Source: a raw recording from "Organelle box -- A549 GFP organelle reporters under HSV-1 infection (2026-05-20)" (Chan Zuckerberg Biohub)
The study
Live A549 human lung adenocarcinoma cells, each well carrying one GFP-tagged organelle marker, are left uninfected or infected with mCherry-tagged herpes simplex virus 1 (HSV-1) at MOI 3 and imaged on a spinning-disk confocal.

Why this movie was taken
It is one of 16 infected fields (well B2) with the GOLGA2 marker; 9 uninfected fields (well A2) are the controls. It was not chosen for what it shows, and may be uneventful. Four panels of one field: top left, GFP-GOLGA2 (Golgi apparatus), a maximum projection that may not span the whole cell depth; top right, label-free phase, one plane; bottom left, the virus's mCherry, which fills infected cells, one plane; bottom right, Hoechst (DNA), one plane. Eight frames, at 0, 3, 6, 9, 12, 15, 18 and 21 h after virus was added; 0.349 µm per pixel. Cells can move, divide or detach unseen between frames. Fluorescence is reduced in size, shown at gamma 0.7 with fixed contrast, and the brightest parts can saturate. Bleaching, drift and focus are uncorrected. Fields of one well may overlap and are not independent replicates.

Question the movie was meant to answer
Do the Golgi marker, cell shape, nuclear DNA stain and viral mCherry signal change over 21 h after virus is added, and if so when and in which cells?

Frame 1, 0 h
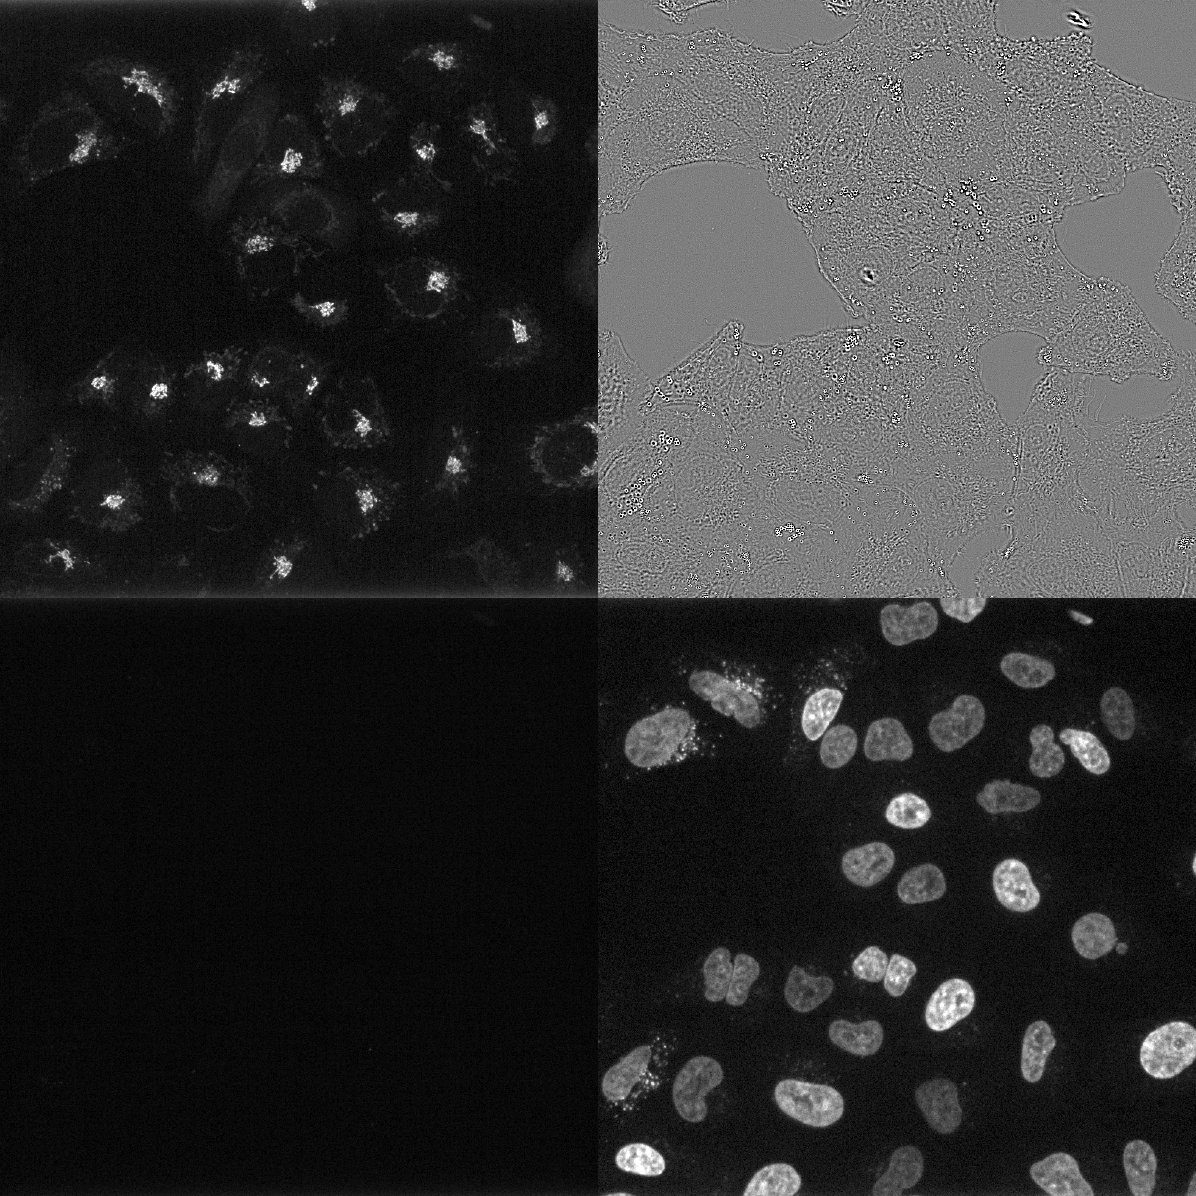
These A549 lung epithelial cells form a subconfluent sheet, spread flat and joined into patches around bare gaps. Each keeps its Golgi stacks linked into a ribbon, which in other cells microtubules and dynein gather around the centrosome. GOLGA2 (GM130) is a cis-Golgi matrix protein that helps tether incoming vesicles and link stacks, so GFP-GOLGA2 reports how that ribbon is organised. HSV-1 will test this arrangement: in other work it delivers its genome to the nucleus, builds replication compartments that push host chromatin aside, and uses Golgi-related membranes for glycoprotein processing and envelopment, often dispersing the Golgi.

At 0 h the cells look uninfected. Most hold a compact GOLGA2 cluster beside the nucleus, with fainter puncta around it; a few show only diffuse GFP, probably from low or mislocalised marker. Nuclei are smooth and oval to kidney-shaped with textured chromatin, and one has a small DNA body beside it, probably a micronucleus. Closely paired small nuclei may be recent daughters, which could explain their smaller Golgi clusters. Hoechst puncta in the cytoplasm of a few cells predate any viral effect and are possibly dye in lysosomes. No cell shows mCherry, as expected before viral gene expression, so this says nothing about which cells virus has reached.

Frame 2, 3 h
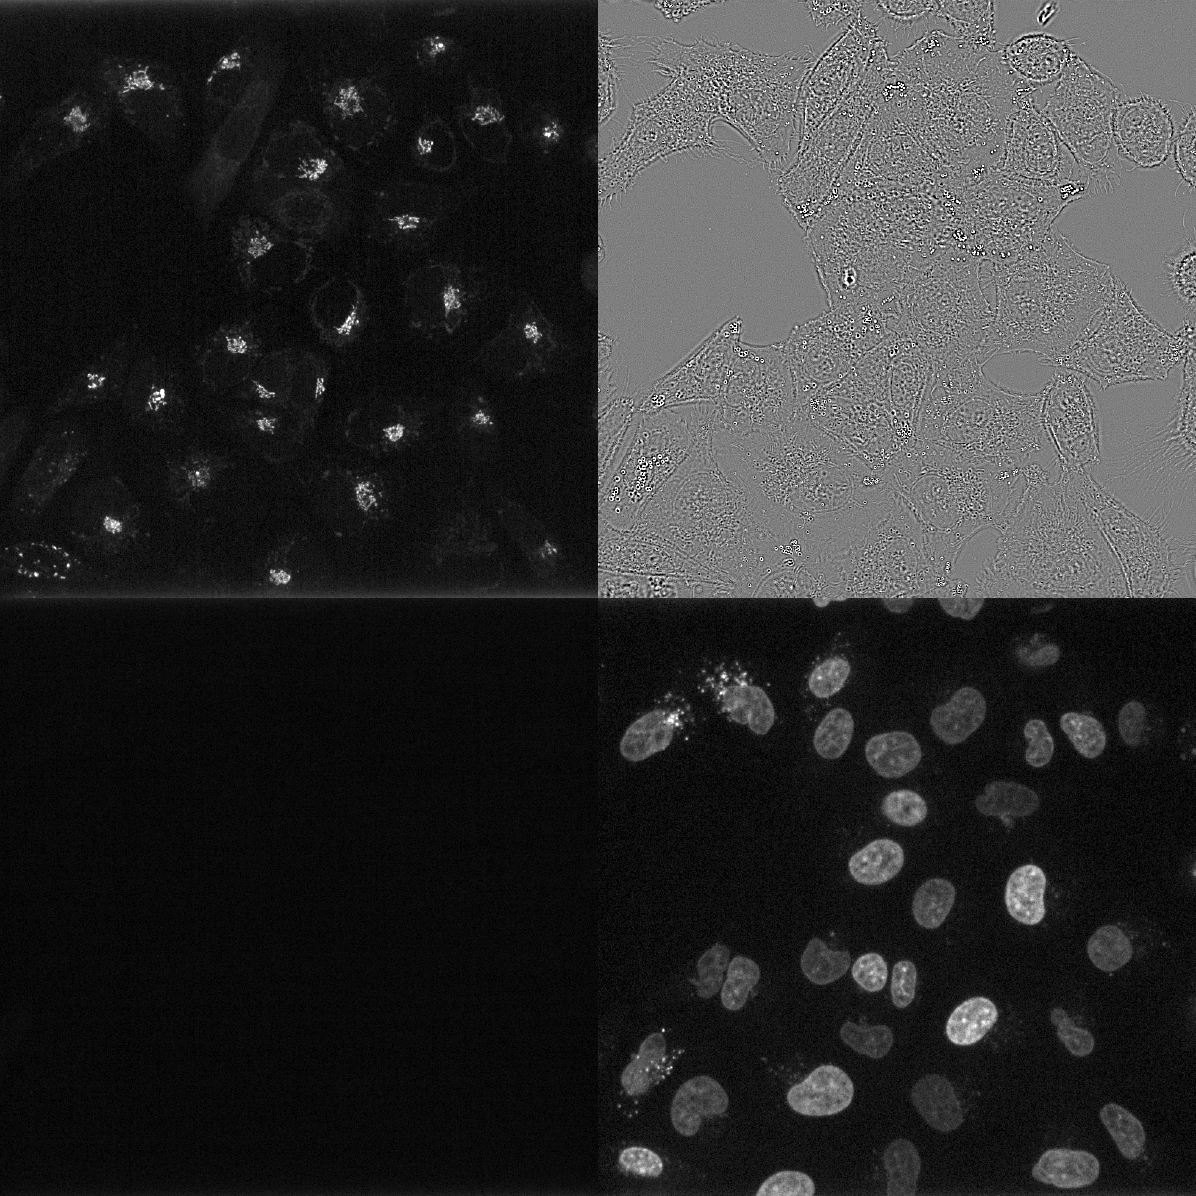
Many cells are pulling in their margins and loosening contact with neighbours: smooth lamellae have given way to concave borders with fine retraction fibres, and several cells near the right side now look more compact and sharply outlined. This suggests actomyosin contraction with weakening adhesion. Uninfected fields keep spreading over the same 3 h while other infected fields retract too, so handling or imaging alone is unlikely. Virus, or something else in the inoculum, is the likelier cause, though the comparison rests on one well of each.

Most cells still keep GOLGA2 clustered beside the nucleus, so no general Golgi breakup accompanies the shape change. In one cell at the lower left, a branched ribbon has become scattered bright puncta around an intact interphase nucleus, so mitotic breakup is unlikely; early infection or other stress is possible.

Median nuclear stain has fallen by about a third and a few nuclei have become creased or knobbly, perhaps as their cells contract. Uninfected nuclei also dim, by 12–30%, so bleaching or dye loss explains part of the fall. mCherry remains undetectable, so viral expression may have begun below detection, and none of these cells can yet be called infected.

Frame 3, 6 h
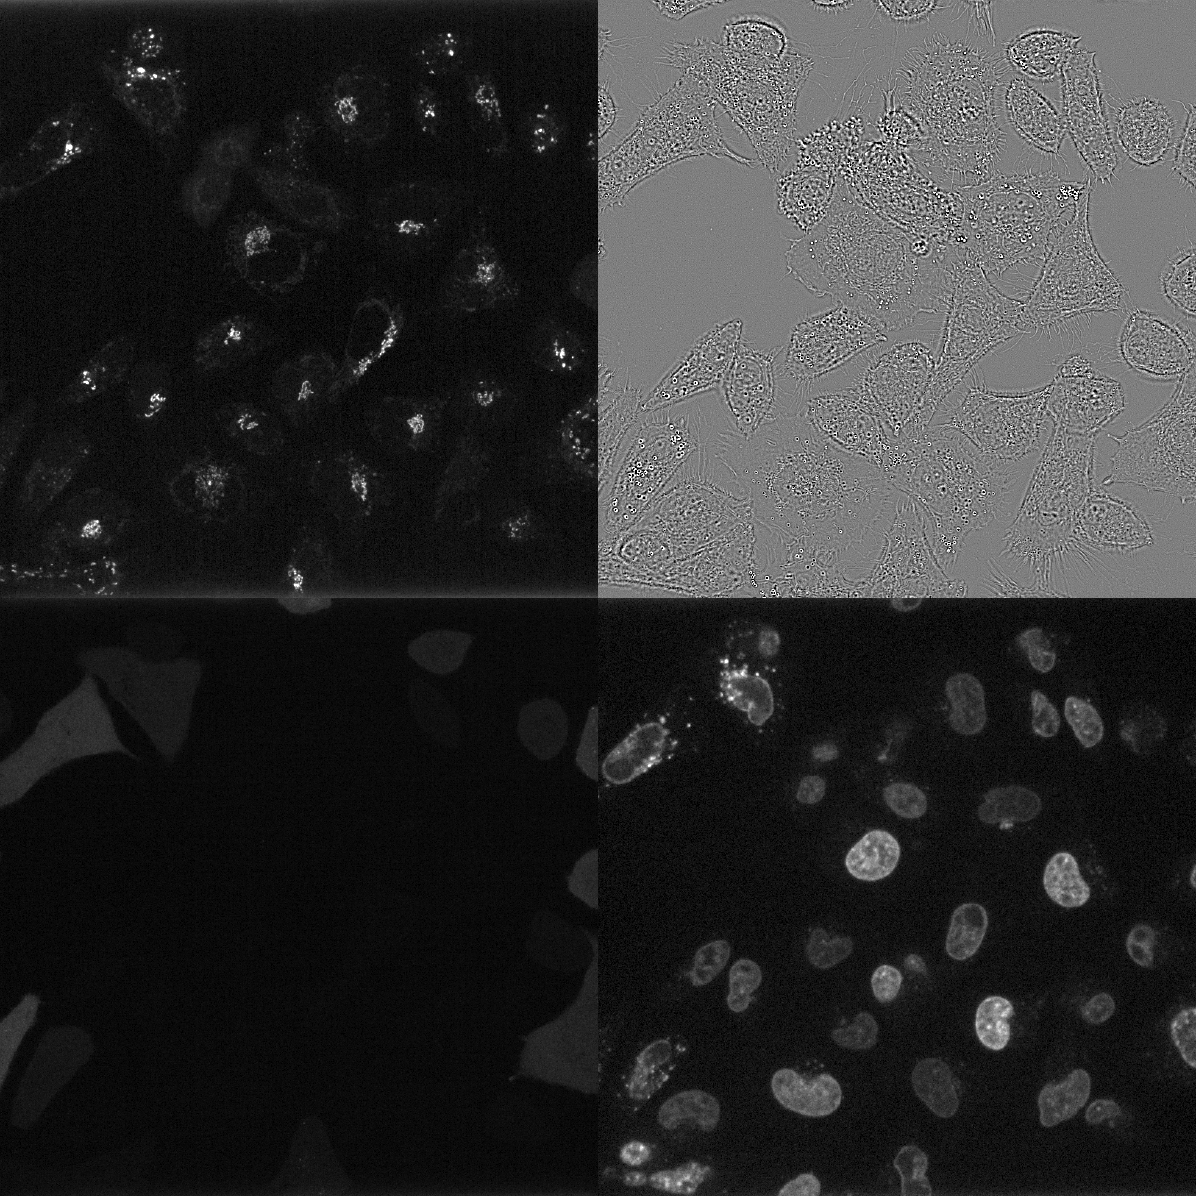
HSV-1 gene expression is now detectable: mCherry fills a minority of cells, about 10 of 35, with large cell-to-cell differences probably reflecting virus dose and timing. The brightest include the upper-left pair and cells at the left and right margins.

In the upper-left pair, nuclear DNA has thinned centrally and gathered at a rim, consistent with replication compartments displacing chromatin. Their GOLGA2 ribbons have broken into separate perinuclear clumps and puncta, and a positive cell at the right edge has puncta around its nucleus, suggesting that infection disrupts Golgi linkage. Many mCherry-negative cells keep compact Golgi. One negative cell, however, has a DNA-poor nuclear region and a Golgi drawn along its nucleus, perhaps infection before detectable reporter.

Retraction has widened gaps, including between negative cells, so mCherry does not mark every affected cell. In the upper centre, negative cells have become crowded and granular, with small or smeared nuclei. Two of them have shown only diffuse GFP since 0 h, so their missing Golgi cluster is not new, but a neighbour's compact cluster has broken into faint puncta. They may be dying, from stress or from infection with little reporter expression.

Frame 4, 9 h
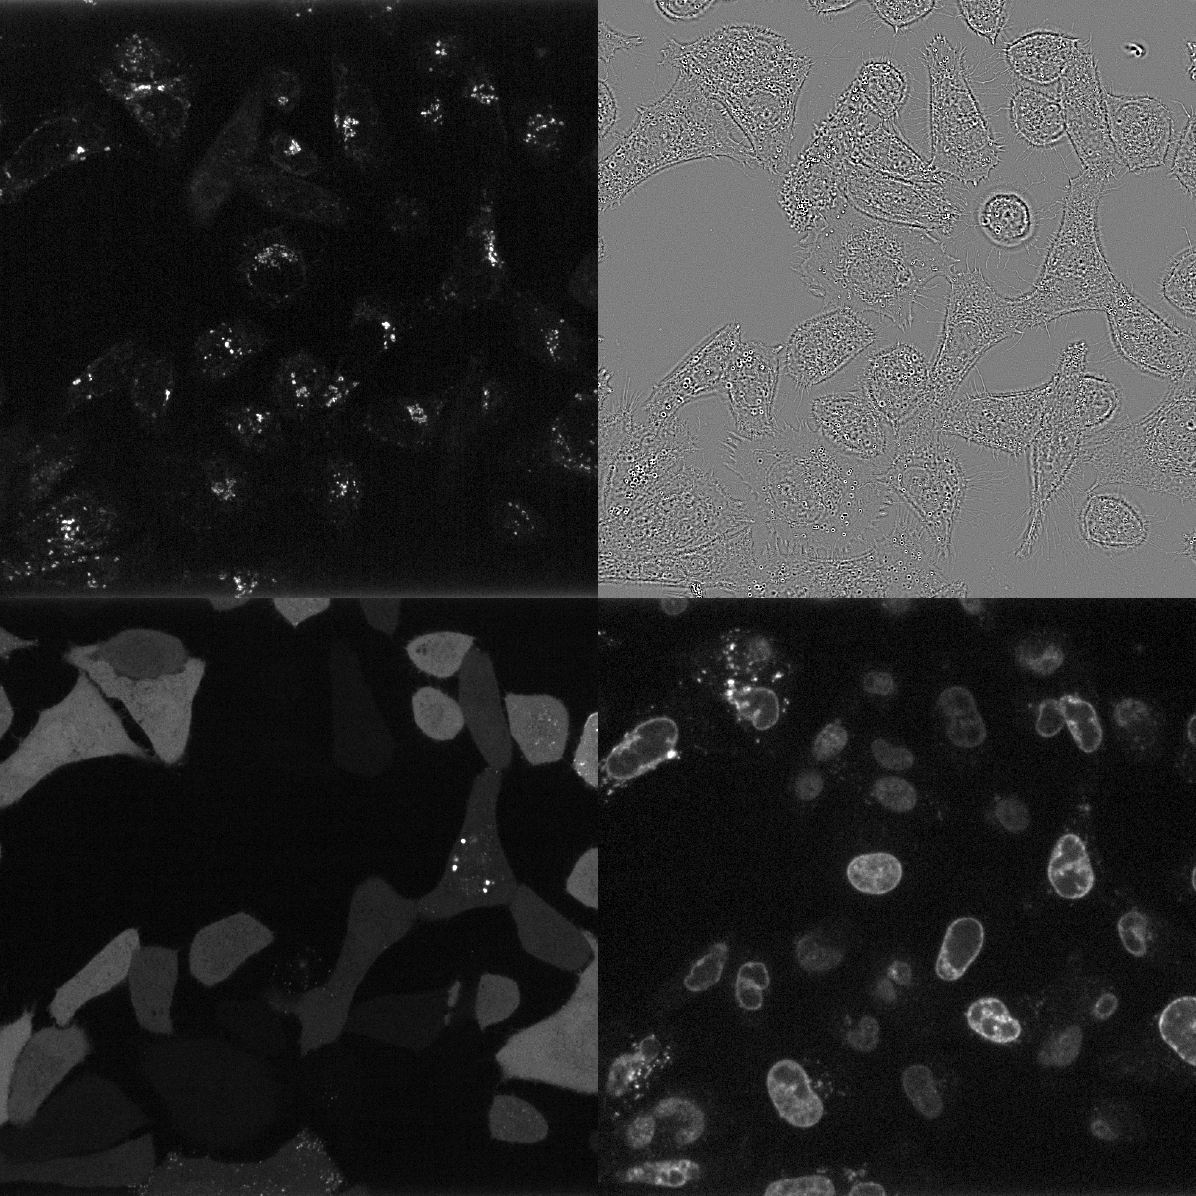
Viral gene expression has spread to most of the sheet, about 25 of 36 nuclei: cells positive at 6 h carry much more mCherry, and many formerly negative neighbours now show it dimly. The staggered onset probably reflects dose and pace of infection within one inoculum. Bright mCherry foci in a few cells could be reporter aggregates or endolysosomal cargo.

Nuclei of newly positive cells are hollowing, with chromatin pushed to the rim and between DNA-poor areas, as expansion of replication compartments would do. The negative cell flagged at 6 h is now positive, supporting infection before detectable reporter; its drawn-out Golgi has broken into two groups of puncta at opposite ends of the nucleus. Elsewhere GOLGA2 clusters have loosened into separate puncta, while uninfected fields keep compact ribbons at this time. One still-negative cell keeps textured chromatin although its Golgi has spread along the nucleus.

Another negative cell has rounded up with dispersed GOLGA2 but no condensed chromosomes, so mitosis looks unlikely. The upper-centre cells I suspected were dying have mostly spread again, making death unlikely for them.

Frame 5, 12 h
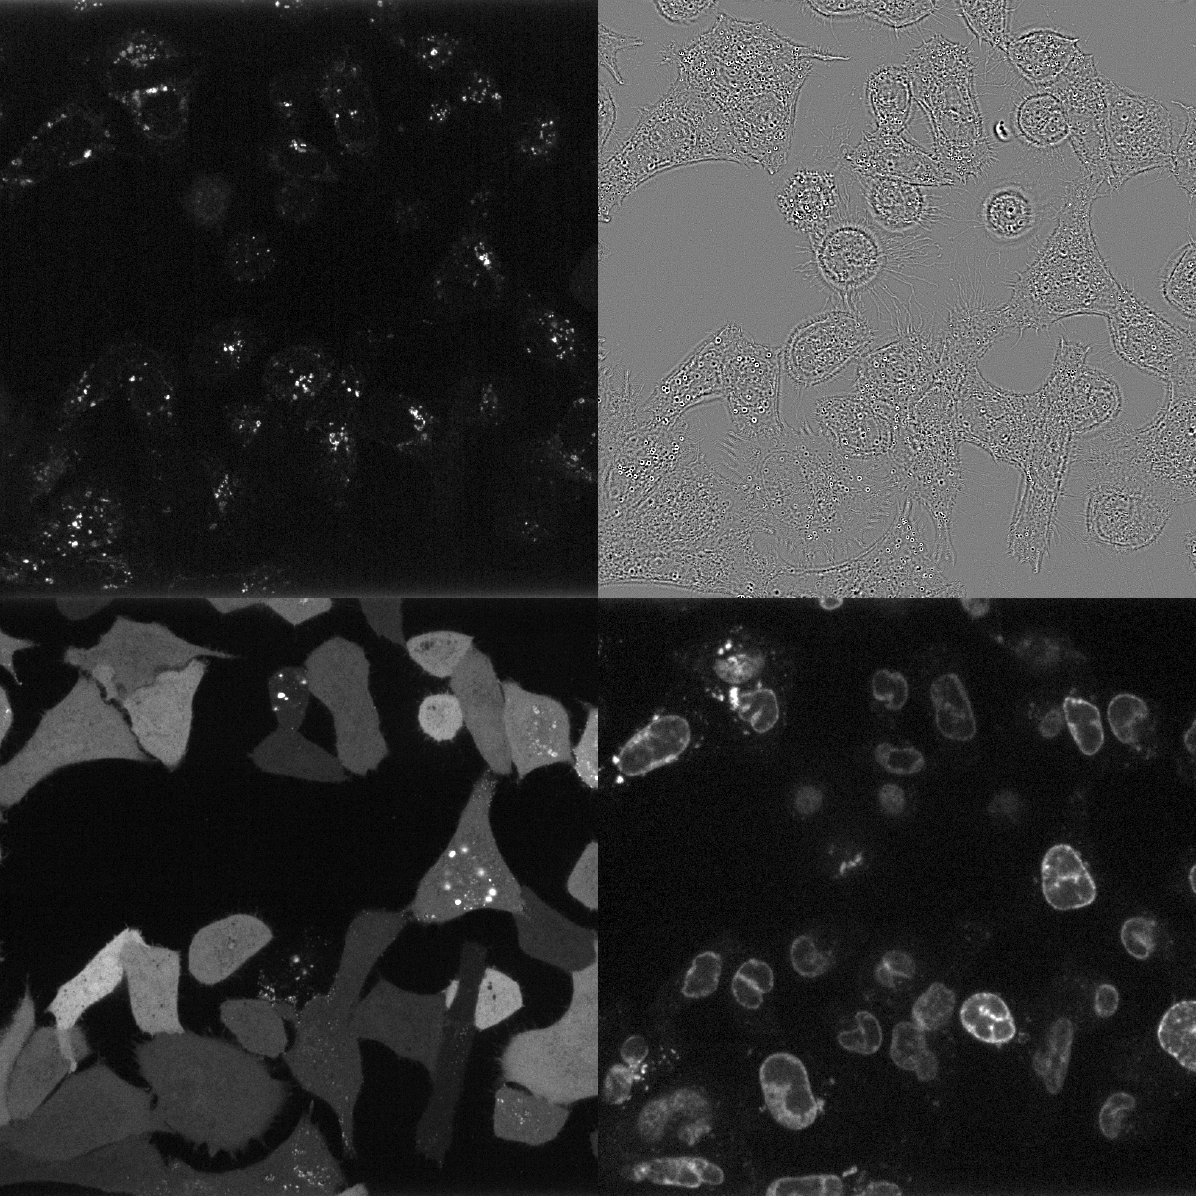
Viral expression has now reached nearly every spread cell. The upper-centre group and the large flat cell at the lower left have gone from little or no mCherry to clear signal, and many of their nuclei now show DNA-poor interiors with chromatin at the rim. The cell flagged at 6 h and a neighbour that had almost no mCherry at 9 h now form one long body with even signal and two touching nuclei. Viral glycoproteins have probably fused them, although overlap could mimic this. One central cell, with two nuclei pressed together and thinning inside, has mostly mCherry puncta, so replication may again be running ahead of diffuse reporter. GOLGA2 has scattered further in many positive cells, though some keep bright clumps.

The negative cell with textured chromatin has instead entered mitosis: it has rounded up on long retraction fibres, with condensed, irregularly aligned chromosomes and faint, dispersed GOLGA2. Its Golgi spreading at 9 h was therefore probably premitotic unlinking, not infection. HSV-1 usually blocks division, so this cell is probably uninfected or very early in infection.

Two negative cells with diffuse GFP have rounded up without condensed chromosomes. One is coarsely blebbed, so my dismissal of death was premature there.

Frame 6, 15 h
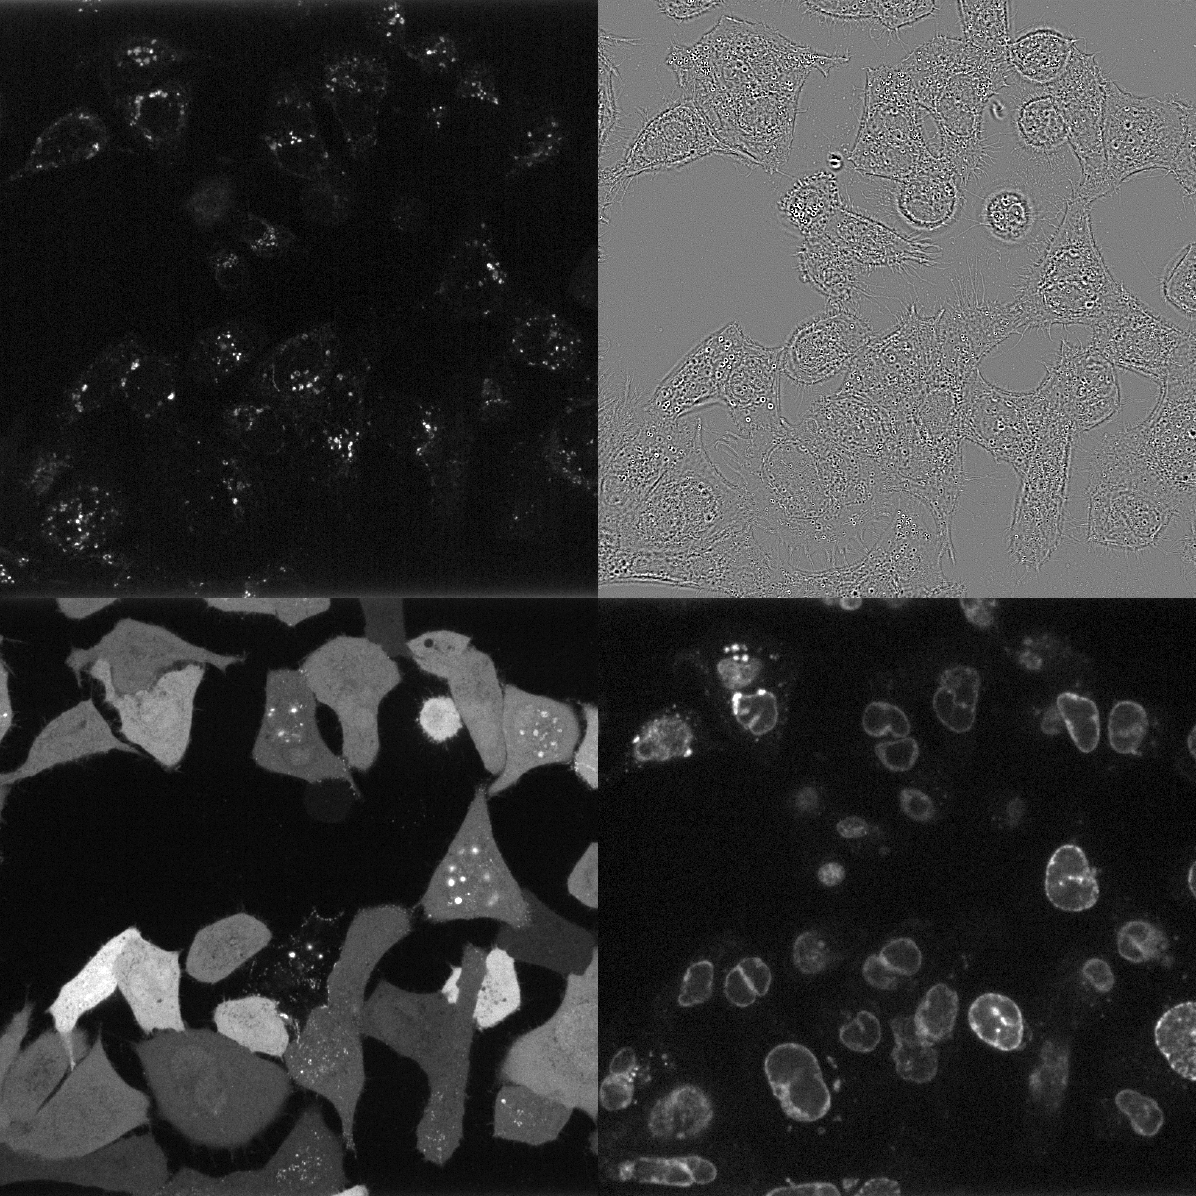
The cells are now splitting into two outcomes. The mitotic cell has divided: two small-nucleated, mCherry-negative daughters have spread in its place, each with GOLGA2 puncta regathering beside its nucleus. Completing division and starting Golgi reassembly strengthens the view that their mother was uninfected or barely infected.

Elsewhere infection advances. mCherry has climbed steeply in a small lower-centre cell, and many nuclei have larger, smoother DNA-poor interiors, as if replication compartments are merging. A rounded negative cell I grouped with the possibly dying ones now has faint mCherry and rim-like DNA, so infection probably explains it; its blebbed neighbour remains rounded and negative.

In the upper centre, two similarly dim cells that met at a narrow neck at 12 h now form one body with even mCherry and touching nuclei, as viral fusion would produce. An upper-right pair has reached matching mCherry, but a faint seam and well-separated nuclei suggest simple contact. The central cell has at most a faint diffuse haze but has gained mCherry puncta, some along its margin, so these may be material from neighbours. Its GOLGA2 remains as puncta grouped beside the two nuclei, with a fine thread curving past them.

